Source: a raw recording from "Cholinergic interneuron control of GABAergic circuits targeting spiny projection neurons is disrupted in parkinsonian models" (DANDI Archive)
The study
Cholinergic interneurons release acetylcholine in the striatum, where it acts on GABAergic interneurons that regulate spiny projection neurons. The authors ask how this circuit compares in control mice and mouse models of Parkinson's disease.

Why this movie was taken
It is one of many repeated trials, from control and Parkinson's-model mice, imaging electrically evoked acetylcholine release; it was not chosen for what it shows. This is a model mouse (C57BL/6 male; keywords include dopamine depletion), mouse 2, slice 2, field 4, trial 1: striatum in a live 280 µm sagittal slice, two-photon imaging of GRAB-ACh3.0, a membrane sensor that brightens on binding extracellular acetylcholine. No drug is named in the caption. Left: fluorescence, fixed contrast. Right: dF/F against the 3 s before the pulse, -20% (black) to +150% (white), more heavily smoothed. The field is a disc 50 µm across (0.13 µm raw pixels, enlarged 3x); black corners and central dot are unscanned. 186 frames, about 0.051 s apart, 0 to 9.504 s. One electrical pulse is logged at 4.95 s, from a bipolar electrode outside the field. Three-frame smoothing blurs timing slightly; fine flicker is photon noise; motion and bleaching are uncorrected.

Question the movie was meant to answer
Does the acetylcholine signal change around a single pulse, and if so when, where, how much and for how long?

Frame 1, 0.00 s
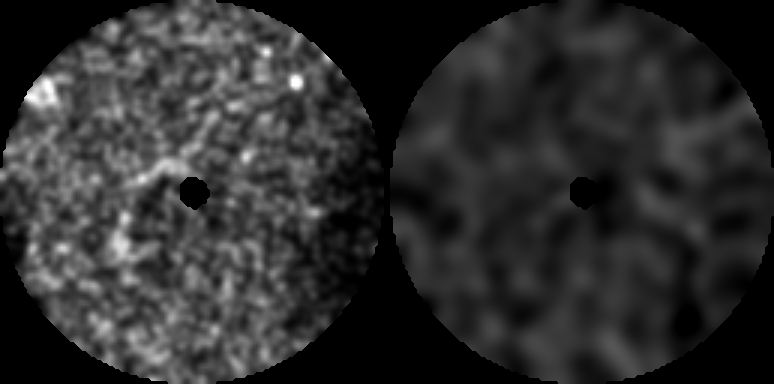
The striatal neuropil is at rest here, about five seconds before the pulse. Cholinergic interneurons are only 1-3% of striatal neurons, but other work shows that their dense, varicose axons reach nearly all of the tissue. Many fire spontaneously even in slices, so resting need not mean free of acetylcholine. Released transmitter acts on nicotinic receptors, including those on GABAergic interneurons that restrain spiny projection neurons, and on muscarinic receptors, until acetylcholinesterase destroys it within milliseconds. Dopamine normally brakes these cells through D2 receptors, so dopamine loss could alter release.

GRAB-ACh3.0, built on a muscarinic receptor, reports acetylcholine reaching the membranes that carry it, not which axon released it. Those membranes form a fine mesh of processes across the field, with a brighter curved process, probably a dendrite or thick neurite, beside the centre. The dim region along one edge probably holds a cell body, fibre bundle or vessel with little sensor, and its dF/F will be noisier.

Sensor occupancy is near its baseline: dF/F is low and patchy, with no coherent hotspot, and the mottling fits photon noise. The pulse will test how much acetylcholine the local axons release together and how quickly it is cleared.

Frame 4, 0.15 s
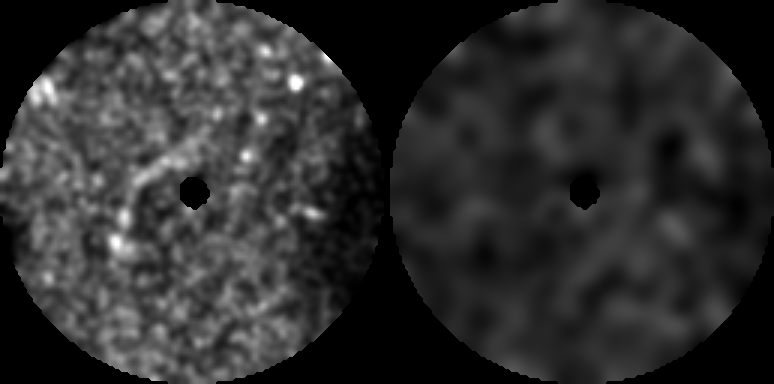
The acetylcholine signal stays at baseline, with no sign that the cholinergic axons fire together in these first 150 ms. The faint dF/F patches change shape and place from frame to frame. In other work, GRAB-ACh3.0 takes hundreds of milliseconds or longer to fade, so a real release event should hold its position and decay gradually. The two patches lasting about 0.1 s lie near the sensor-poor edge, where few photons make dF/F unreliable and the three-frame smoothing can carry noise forward.

This does not show that the cholinergic interneurons are silent. Scattered release from single varicosities could be broken down by acetylcholinesterase before enough sensor binds to rise above noise, and any steady tone is already part of the baseline.

The curved neurite now shows more continuously, with bright swellings toward one end. These probably mark dense or folded sensor-bearing membrane rather than release sites, because dF/F does not rise along them.

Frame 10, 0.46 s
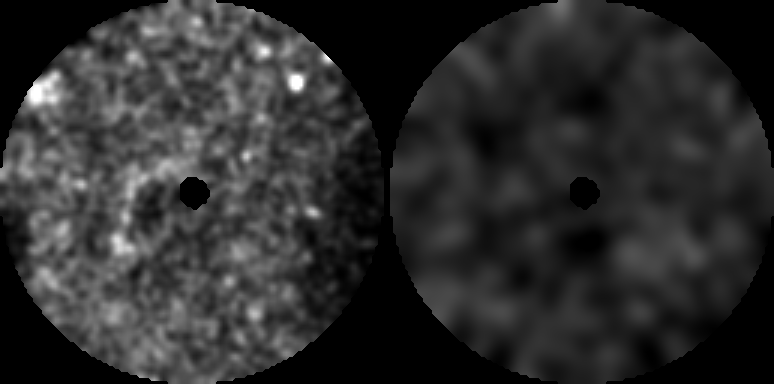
The striatal tissue is still at rest. Over these 300 ms the cholinergic axons produce no shared acetylcholine rise that the sensor can resolve. The most suggestive feature is a faint, broad dF/F patch between the centre and the sensor-poor edge, seen over the last two or three frames. It is no stronger than the mottling elsewhere and lasts about as long as the three-frame smoothing, so it doesn't yet count as release. A real transient would probably outlast it, given the sensor's slow unbinding.

A thin process running from the curved neurite toward the nearby edge of the field shows around 0.26-0.36 s and then fades, without a matching dF/F rise. It is probably a fine neurite near the limit of detection, or one slipping slightly in and out of focus. The curved neurite has also become patchier, so its greater continuity at 0.15 s was probably noise or focus rather than a change in the cell.

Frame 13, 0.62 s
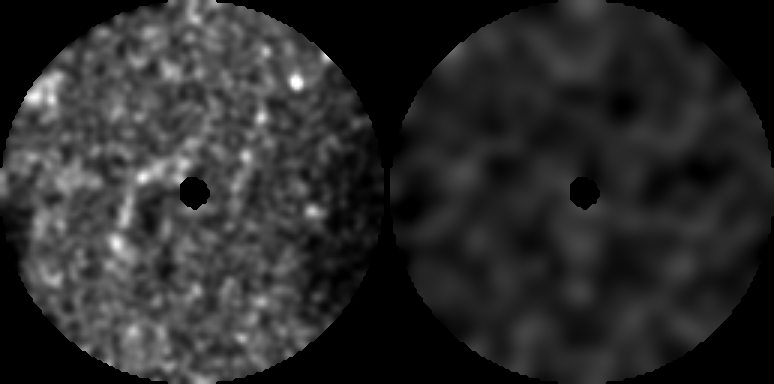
The striatal tissue remains at rest, and the cholinergic axons still produce no acetylcholine rise that stands out from noise. The broad dF/F patch between the centre and the sensor-poor edge weakens by 0.51 s and has broken up by 0.57-0.62 s. That supports reading it as noise, since sensor loaded by real release should have faded in place over a longer time. A curved dF/F streak near the same edge at 0.57 s is already weaker and reshaped one frame later, so it doesn't count as release either.

The curved neurite looks continuous again and can be followed past the centre. On the other side of the centre, a row of bright spots now suggests a second, thinner beaded process. It could be a varicose axon or a spiny dendrite, but the sensor marks membrane, not cell type. Neither process gains matching dF/F, so their clearer outlines probably reflect small focus shifts or photon noise rather than acetylcholine binding.

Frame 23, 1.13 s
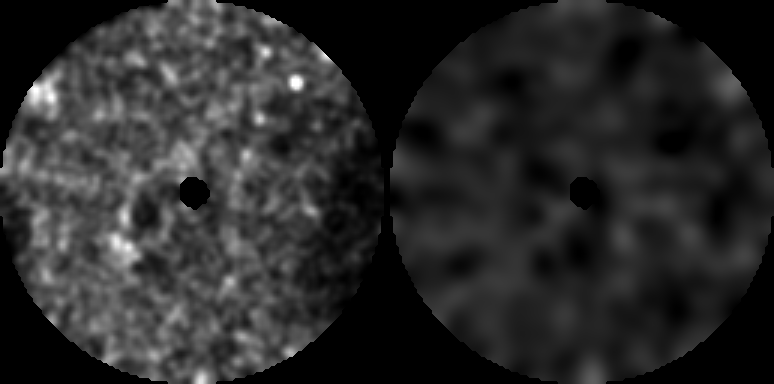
The cholinergic axons still produce no resolvable shared acetylcholine rise, now for over a second of rest. Where the curved neurite meets the centre, dF/F brightens slightly at 0.87 s as that stretch of membrane also looks brighter, but both have faded by 0.98 s. Sensor loaded by real release would probably fade more slowly, so noise or a small focus shift fits better.

A compact bright spot keeps its position and brightness throughout, so the slice is hardly drifting sideways. It is probably clustered sensor or an autofluorescent granule. The curved neurite is patchier by 1.13 s, and the beaded row across the centre appears only in pieces, so its identity as a single process remains uncertain. A small dark pocket in the neurite's bend recurs across frames and is probably a profile lacking sensor, such as an unlabelled dendrite or axon bundle, rather than a place where acetylcholine has fallen.

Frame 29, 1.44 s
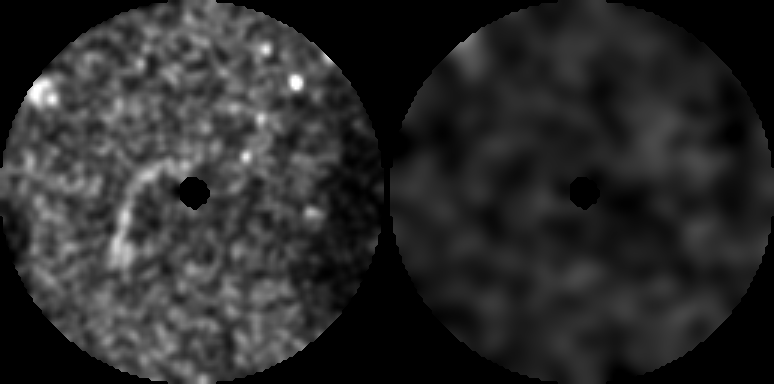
The striatal tissue is still at rest, and the cholinergic axons produce no shared acetylcholine rise. A dF/F patch between the centre and the sensor-poor edge is the strongest local one so far, touching about 45% at 1.18 s, but it is weaker at 1.23 s and gone by 1.28 s. That is about as long as the smoothing can carry noise, so photon noise in this dim margin is likeliest; a single brief, local release event cannot be excluded.

The curved neurite looks like a continuous arc by 1.39-1.44 s, while the dark pocket in its bend becomes less distinct. The neurite is no brighter than its average here, so photon noise is enough to explain the cleaner outline and neither binding nor a change of focus need be invoked. Two beads across the centre also reappear at 1.34-1.44 s, which supports their being real structures, though not that they belong to one process. A faint dF/F patch overlaps them at 1.39-1.44 s, but it is no stronger than mottling elsewhere, so noise explains it as well as local release from a varicosity.

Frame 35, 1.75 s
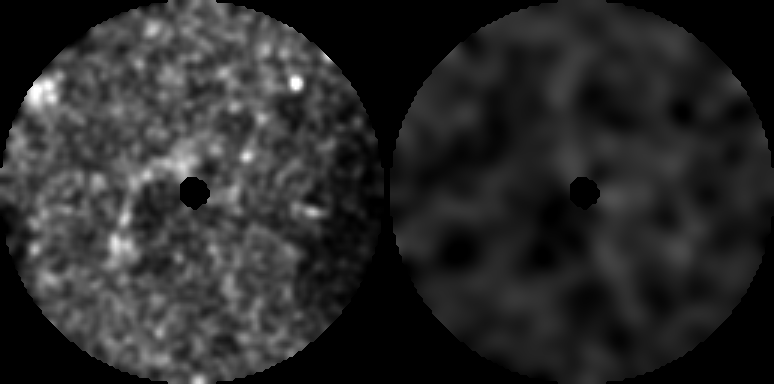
The striatal tissue remains at rest, and the cholinergic axons still produce no acetylcholine rise across the field. The dF/F patch over the two beads is gone by 1.49 s, which weakens the case for release from a varicosity there. Another patch near the sensor-poor edge at 1.54 s fades within about 0.1 s.

A faint dF/F streak running away from the centre is harder to dismiss. It holds roughly the same line from about 1.59 to 1.75 s, averaging near 14%, which is longer and more coherent than the usual mottling, and a thin process along that line brightens by about 20% at the same time. A small local release of acetylcholine onto that membrane would do this. So would a fine neurite slipping briefly into focus, although the curved neurite beside it does not measurably dim, as a general focus shift might make it do. Seen once, and picked out from many patches, it is a candidate for spontaneous local release rather than evidence of it.

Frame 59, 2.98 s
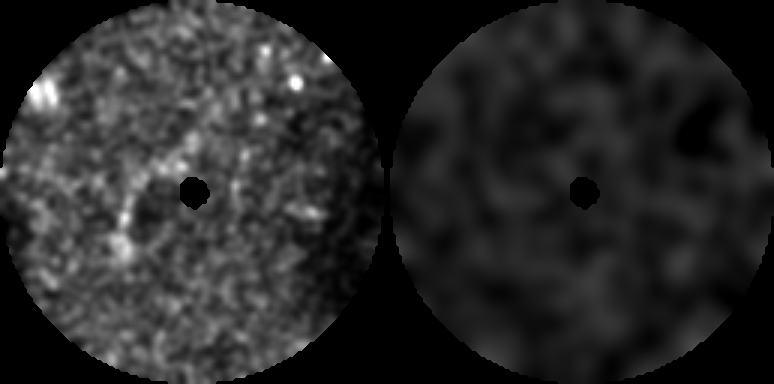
The striatal tissue is still at rest, and the cholinergic axons produce no resolvable shared acetylcholine rise. The dF/F streak that was hard to dismiss is gone by 1.95 s. Another, at a different angle nearer the sensor-poor edge, is absent by 2.16 s. Later patches also fail to hold their place between views about 0.2 s apart, so noise fits better than transmitter bound to slowly unbinding sensor.

From about 1.95 s the tissue is inside the dF/F reference window, so its average must sit near zero. The first half second lay about 6% higher, and the signal has slid down smoothly since. That slow, featureless fall is what bleaching of the sensor would give; a gradual loss of acetylcholine tone would look the same, but nothing here requires it.

The curved neurite recurs with a straight continuation past the centre at 2.16, 2.36 and 2.98 s, which supports a single long process, probably a dendrite. It gains no matching dF/F, so its patchiness at 2.77 s probably reflects photon noise.

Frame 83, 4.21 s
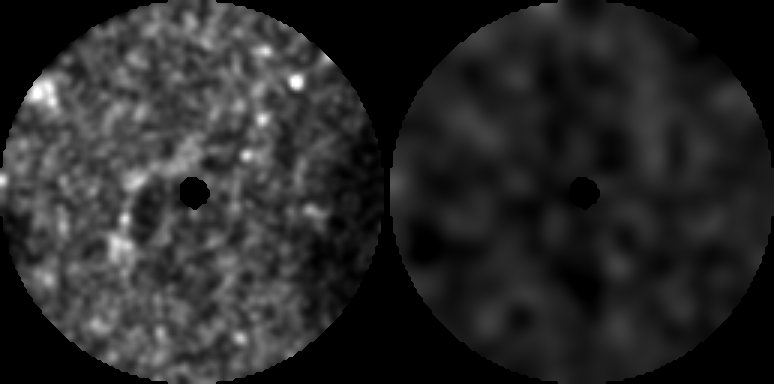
The striatal tissue remains at rest as the pulse approaches, and the cholinergic axons produce no acetylcholine rise that the sensor can resolve. The dF/F patches rearrange between views about 0.2 s apart, and none spreads or fades in place as sensor-bound transmitter should. All these frames lie within the reference window, which fixes their average near zero but would not hide a large shared burst; none appears.

Two beads on the far side of the centre from the curved neurite recur in the same places at 3.39 and 4.21 s, strengthening the case for stable structures, perhaps varicosities or spines. A faint dF/F streak partly overlaps one at 4.21 s, but that bead was already bright at 3.39 s without a matching rise, so noise or focus explains it as well as local release.

The neurite's straight continuation returns at 3.80 and 4.21 s, again supporting one long process.

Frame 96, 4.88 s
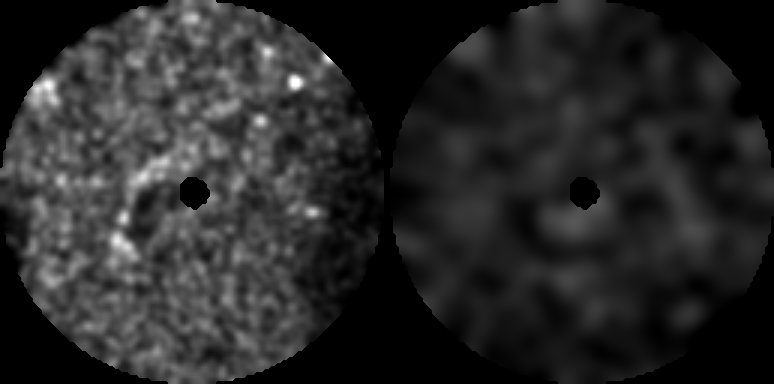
The striatal tissue reaches the pulse, due about 70 ms from now, still at rest: mean dF/F is within about 1% of zero and the cholinergic axons show no acetylcholine rise across the field. dF/F patches change place between views about 0.1 s apart, so none behaves like transmitter held on sensor. Nearly five seconds without a resolvable shared burst means that a large, sustained rise after the pulse could be credited to it with some confidence. It doesn't mean that the interneurons are silent, because tonic release is part of the baseline.

At 4.88 s a dF/F patch appears beside the centre, where the ring of tissue around the unscanned dot averages about 12% while the rest stays near zero. This is probably not release before the pulse. The smoothing borrows from the frame containing the pulse, and the scan appears to reach the centre last within each frame, so the centre would pick up evoked acetylcholine first; other recordings from control and model slices mostly show the same central lead. A streak toward the sensor-poor edge is close to earlier mottling in strength, so noise is likeliest.

The curved neurite and its straight continuation persist at 4.67-4.78 s. The bead nearer the centre fades by 4.88 s while its neighbour stays, which is within noise.

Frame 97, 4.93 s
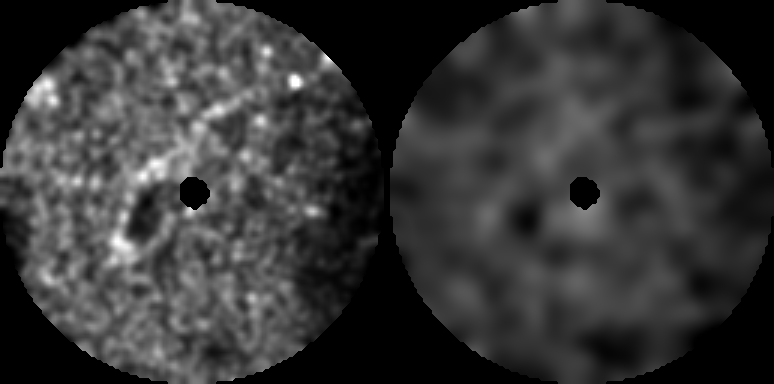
The cholinergic axons appear to be starting a shared release of acetylcholine. For the first time dF/F lifts across most of the field, averaging about 16%, instead of as shifting patches. The pulse is logged about 20 ms after this label, within the time this frame takes to scan, and the smoothing also borrows from the next frame, so this is the leading edge of the response rather than release before the pulse. The shock probably fires many axons at once, letting calcium into their varicosities and driving vesicle fusion.

The rise is about 33% beside the centre and only about 8% at the rim. That looks like acetylcholine spreading outward, but it more likely marks scan order: the rim appears to have been read before the pulse and the centre after it, and the same centre-first gradient appears in control and other model recordings. The patch beside the centre from 4.88 s belongs to this gradient and is not a hotspot.

The pocket in the neurite's bend stays dark in dF/F, as a profile with little sensor would. The neurite's straight continuation looks sharper, but this frame alone cannot separate binding from noise.

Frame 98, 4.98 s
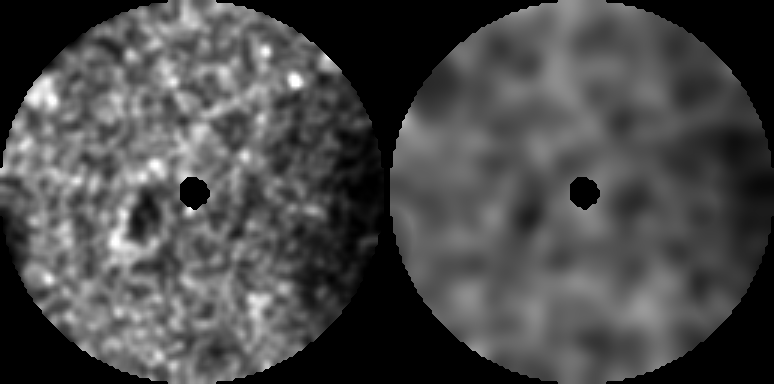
The cholinergic axons' shared acetylcholine response to the pulse is now clear: mean dF/F has more than doubled across most of the field, from about 16% to 38% in one frame. The whole mesh of neuropil brightens with it, so a simple focus shift is unlikely. The straight continuation has gained about 45%, much as the neuropil has; it becomes less distinct because its surroundings have brightened too.

The patch beside the centre no longer stands out, because the tissue farther out has caught up: the centre is near 43% and most of the field 35-43%. The previous frame's central lead has nearly gone, as it should if it came from scan order. Transmitter therefore seems to come from many varicosities, with no single source or travelling front resolved. Three-frame smoothing and a frame every 51 ms blur the true speed of the rise.

The pocket in the neurite's bend and the sensor-poor edge lag behind. They may release less acetylcholine, but light unrelated to the sensor could dilute dF/F there, and the display damps change in dim tissue: at the edge the fluorescence itself rises about 20%, against about 10% in the dF/F view. The curved neurite has risen about 34%, only slightly less than nearby neuropil.

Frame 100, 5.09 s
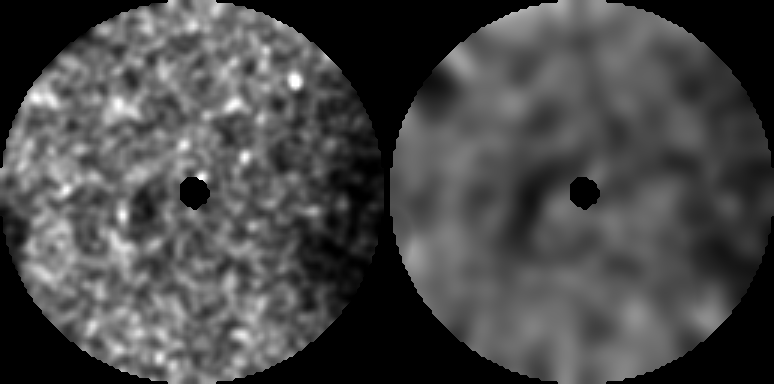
The cholinergic axons' evoked acetylcholine signal has peaked and is already falling: mean dF/F reaches about 44% at 5.03 s and slips to about 37% by 5.09 s, with no plateau. Release from a single pulse is probably over, and the fall should reflect clearance of transmitter as well as its unbinding from the sensor. In other striatal slices, a drug that inhibits acetylcholinesterase prolongs evoked GRAB-ACh3.0 signals [PMC13449880], so this sensor can follow slower clearance rather than only its own unbinding. The response remains broad, and no single hotspot dominates.

A curved strip of low dF/F lengthens from the pocket over 5.03-5.09 s, following the curved neurite. The neurite's signal falls from about 34% at 4.98 s to 13%, while neuropil at the same distance from the centre still holds about 35%, a gap well beyond resting noise. The neurite breaks up in the fluorescence view largely because its surroundings are now brighter while it is back near its resting level. Its membrane may see acetylcholine only briefly, or much of its sensor may sit inside the cell, out of reach; a short focus shift could also contribute. The sensor-poor edge still lags.

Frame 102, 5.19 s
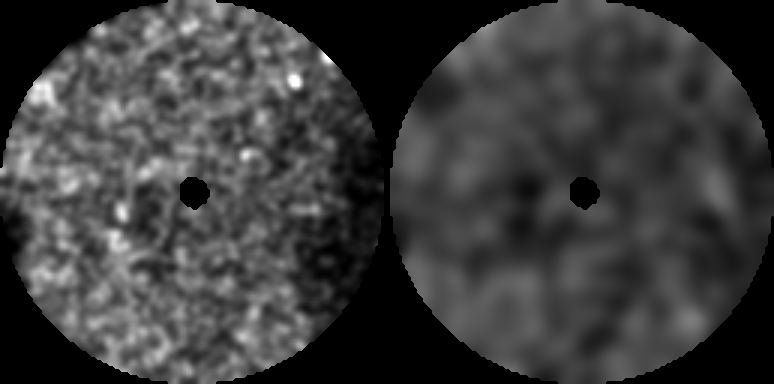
The striatal tissue is rapidly losing its acetylcholine signal: mean dF/F falls to about 29% at 5.14 s and 22% at 5.19 s, half its peak within about 0.24 s of the pulse, and the neuropil mesh dims with it. No second wave of release is visible, so acetylcholinesterase and diffusion are probably outpacing any remaining release while transmitter leaves the sensor. The breadth of the fall argues against a focus shift.

This fall is faster than I expected, so my earlier use of slow sensor decay to dismiss brief patches was too strong, though their shifting positions and baseline-like strength still favour noise.

Brighter and dimmer areas of neuropil now partly match those seen near the peak, more than resting noise would allow. Responses therefore probably differ modestly from place to place, by several percent dF/F, through denser release, sensor that responds better, or less unresponsive background. A patch near the rim, beyond the sensor-poor edge's dim zone, keeps its place as its surroundings fade; so few photons come from there that noise remains likely. The low-dF/F strip along the curved neurite breaks up in outline, but the neurite stays well below nearby neuropil, near 5% against 19%, so its weak response persists.

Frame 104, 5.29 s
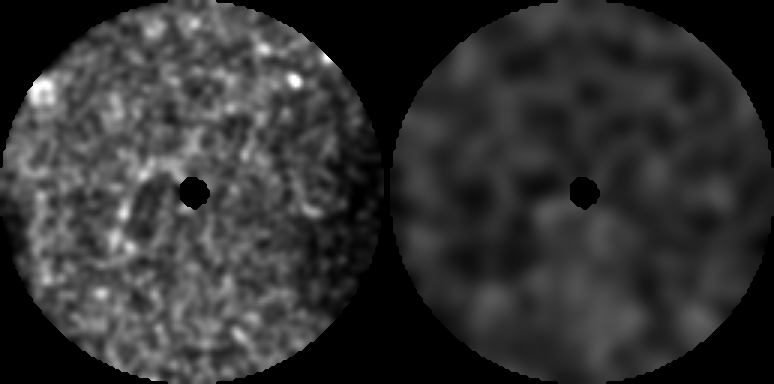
The acetylcholine signal keeps draining from the striatal tissue: mean dF/F falls from about 22% to 15% at 5.24 s and 11% at 5.29 s, a quarter of its peak within 0.35 s of the pulse. No rebound or second burst is visible. Transmitter is probably leaving the sensor faster than any continuing release can reload it, with acetylcholinesterase destroying what comes off, so free acetylcholine near receptors should have fallen earlier than this signal.

The decay is uneven. A broad area from the centre toward the rim on the side away from the curved neurite's upper bend stays about 7% above the rest at 5.29 s, more than resting noise usually gives, while the neurite itself is already near baseline. Slower local clearance is possible, but the difference is small and has only just appeared. The patch near the rim by the sensor-poor edge shrinks at 5.24 s and has largely faded by 5.29 s, weakening the case for denser release there.

The neurite and its dark pocket are distinct again as the surrounding neuropil dims, yet dF/F along the neurite stays near 2-3%, so defocus alone doesn't explain that weak response.

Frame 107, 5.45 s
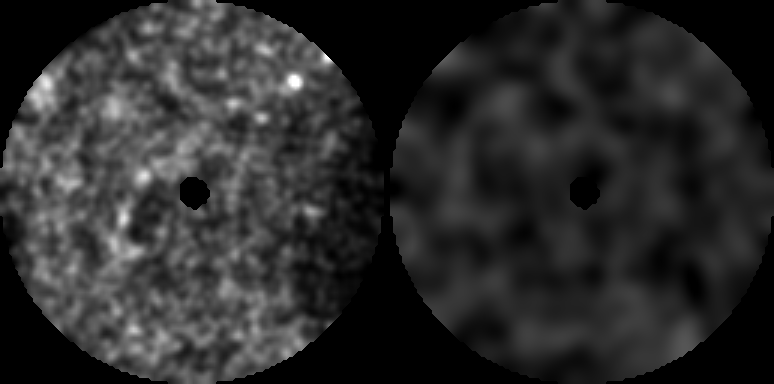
The striatal tissue has now lost nearly all of its evoked acetylcholine signal. Mean dF/F falls from about 11% at 5.29 s to 3-4% at 5.45 s, in smaller steps each frame, so the shared response has almost gone within 0.5 s of the pulse. From 5.09 s the decay follows roughly a single exponential with a time constant near 0.2 s. This tapering fits clearance and unbinding with little reloading: acetylcholinesterase is probably keeping free transmitter low, and the axons show no second burst. Any weak late release could be hidden in the noise.

The broader area on the far side of the centre from the neurite's upper bend stays raised to 5.34 s, shrinks at 5.39 s and nearly merges with the mottling by 5.45 s, so its excess lasted only about 0.1 s and gives little support for lasting local release. A patch at the rim near the sensor-poor edge changes shape but remains; noisy edge pixels could explain it. The neurite stays visible without a matching dF/F rise.

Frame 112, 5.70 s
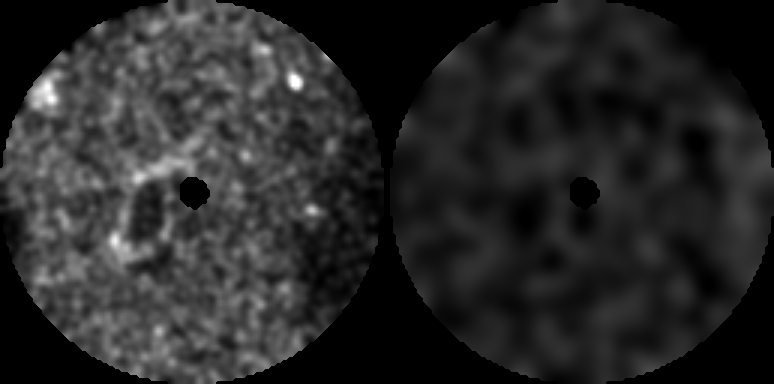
The striatal tissue has returned to its acetylcholine baseline: mean dF/F slips from 3-4% at 5.45 s to around zero by 5.65-5.70 s, so the response to one pulse lasted about 0.7 s. The axons show no second burst, and the sensor has probably released nearly all its evoked acetylcholine, with acetylcholinesterase preventing reloading. Cholinergic interneurons can pause after stimulation in other work, but the scattered low patches here shift from frame to frame and show no shared undershoot; bleaching and noise could mask a small dip in tone.

The rim patch near the sensor-poor edge no longer stands out by 5.55-5.60 s, leaving little evidence for prolonged release there.

The curved neurite stands out again as the surrounding neuropil dims, and its brightness over the neuropil is back to its resting value, so its return reflects lost contrast being restored rather than new binding. By 5.65-5.70 s sensor-bearing membrane almost encircles the dark pocket, which supports a profile with a sensor-poor interior. At about 4 by 7 µm it is smaller than a whole striatal cell body and could be a thick dendrite, a capillary or a grazing section through a soma.

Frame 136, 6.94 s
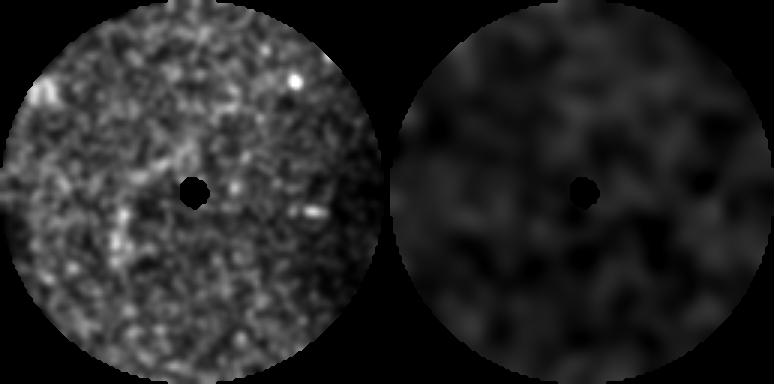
The striatal tissue stays at its acetylcholine baseline from 0.75 to 2 s after the pulse, and the cholinergic axons show no rebound or second shared burst. Mean dF/F settles at about -2 to -3%, close to where the slow slide already seen before the pulse would carry it. Bleaching is therefore enough to explain the sag, and a pause in the interneurons or a lasting fall in acetylcholine tone need not be invoked, though a small one could be hidden. A large low-dF/F patch near the sensor-poor edge at 5.91 s is gone by 6.11 s, so it is probably noise rather than lasting depletion.

At 6.11 s a thin line joins two beads across the centre, and the beads recur in place at 6.52 s. This strengthens the case for one beaded process, perhaps a varicose axon or spiny dendrite, though no matching dF/F rise marks release.

The membrane around the dark pocket looks open by 5.91 s and indistinct by 6.94 s, but the pocket is no brighter than before and these changes are within photon noise, so they do not show the profile opening or leaving focus.

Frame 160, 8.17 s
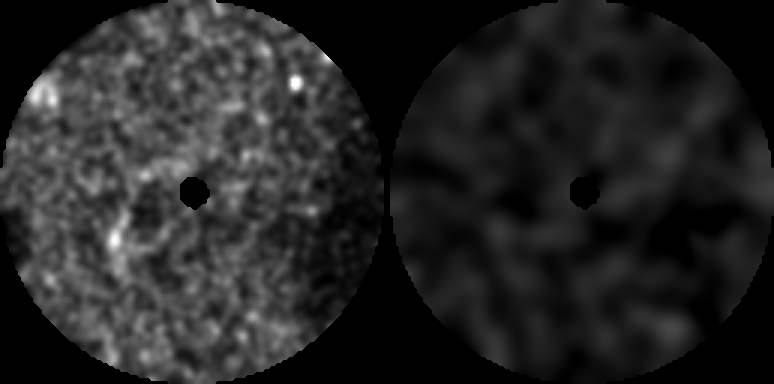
The striatal tissue stays at its acetylcholine baseline from 2 to 3.2 s after the pulse, and the cholinergic axons show no rebound. Mean dF/F edges down to about -3%, at much the same slow rate as before the pulse, which fits continued bleaching better than a change in tone that the pulse set off. The evoked signal took about half a second to fade, so another burst of that size should have shown in these views 0.2 s apart; weaker or briefer release could be missed.

At 8.17 s a low-dF/F area spreads beside the sensor-poor edge, but it was not there in the same form at 7.96 s. Few photons there make noise likelier than a local fall in acetylcholine.

Sensor-bearing membrane curves around much of the dark pocket again at 7.96-8.17 s, supporting an enclosed profile with little sensor inside. The beads across the centre recur at 7.14, 7.76 and 7.96 s without matching dF/F rises, so they are probably stable structures, with no sign here of release.

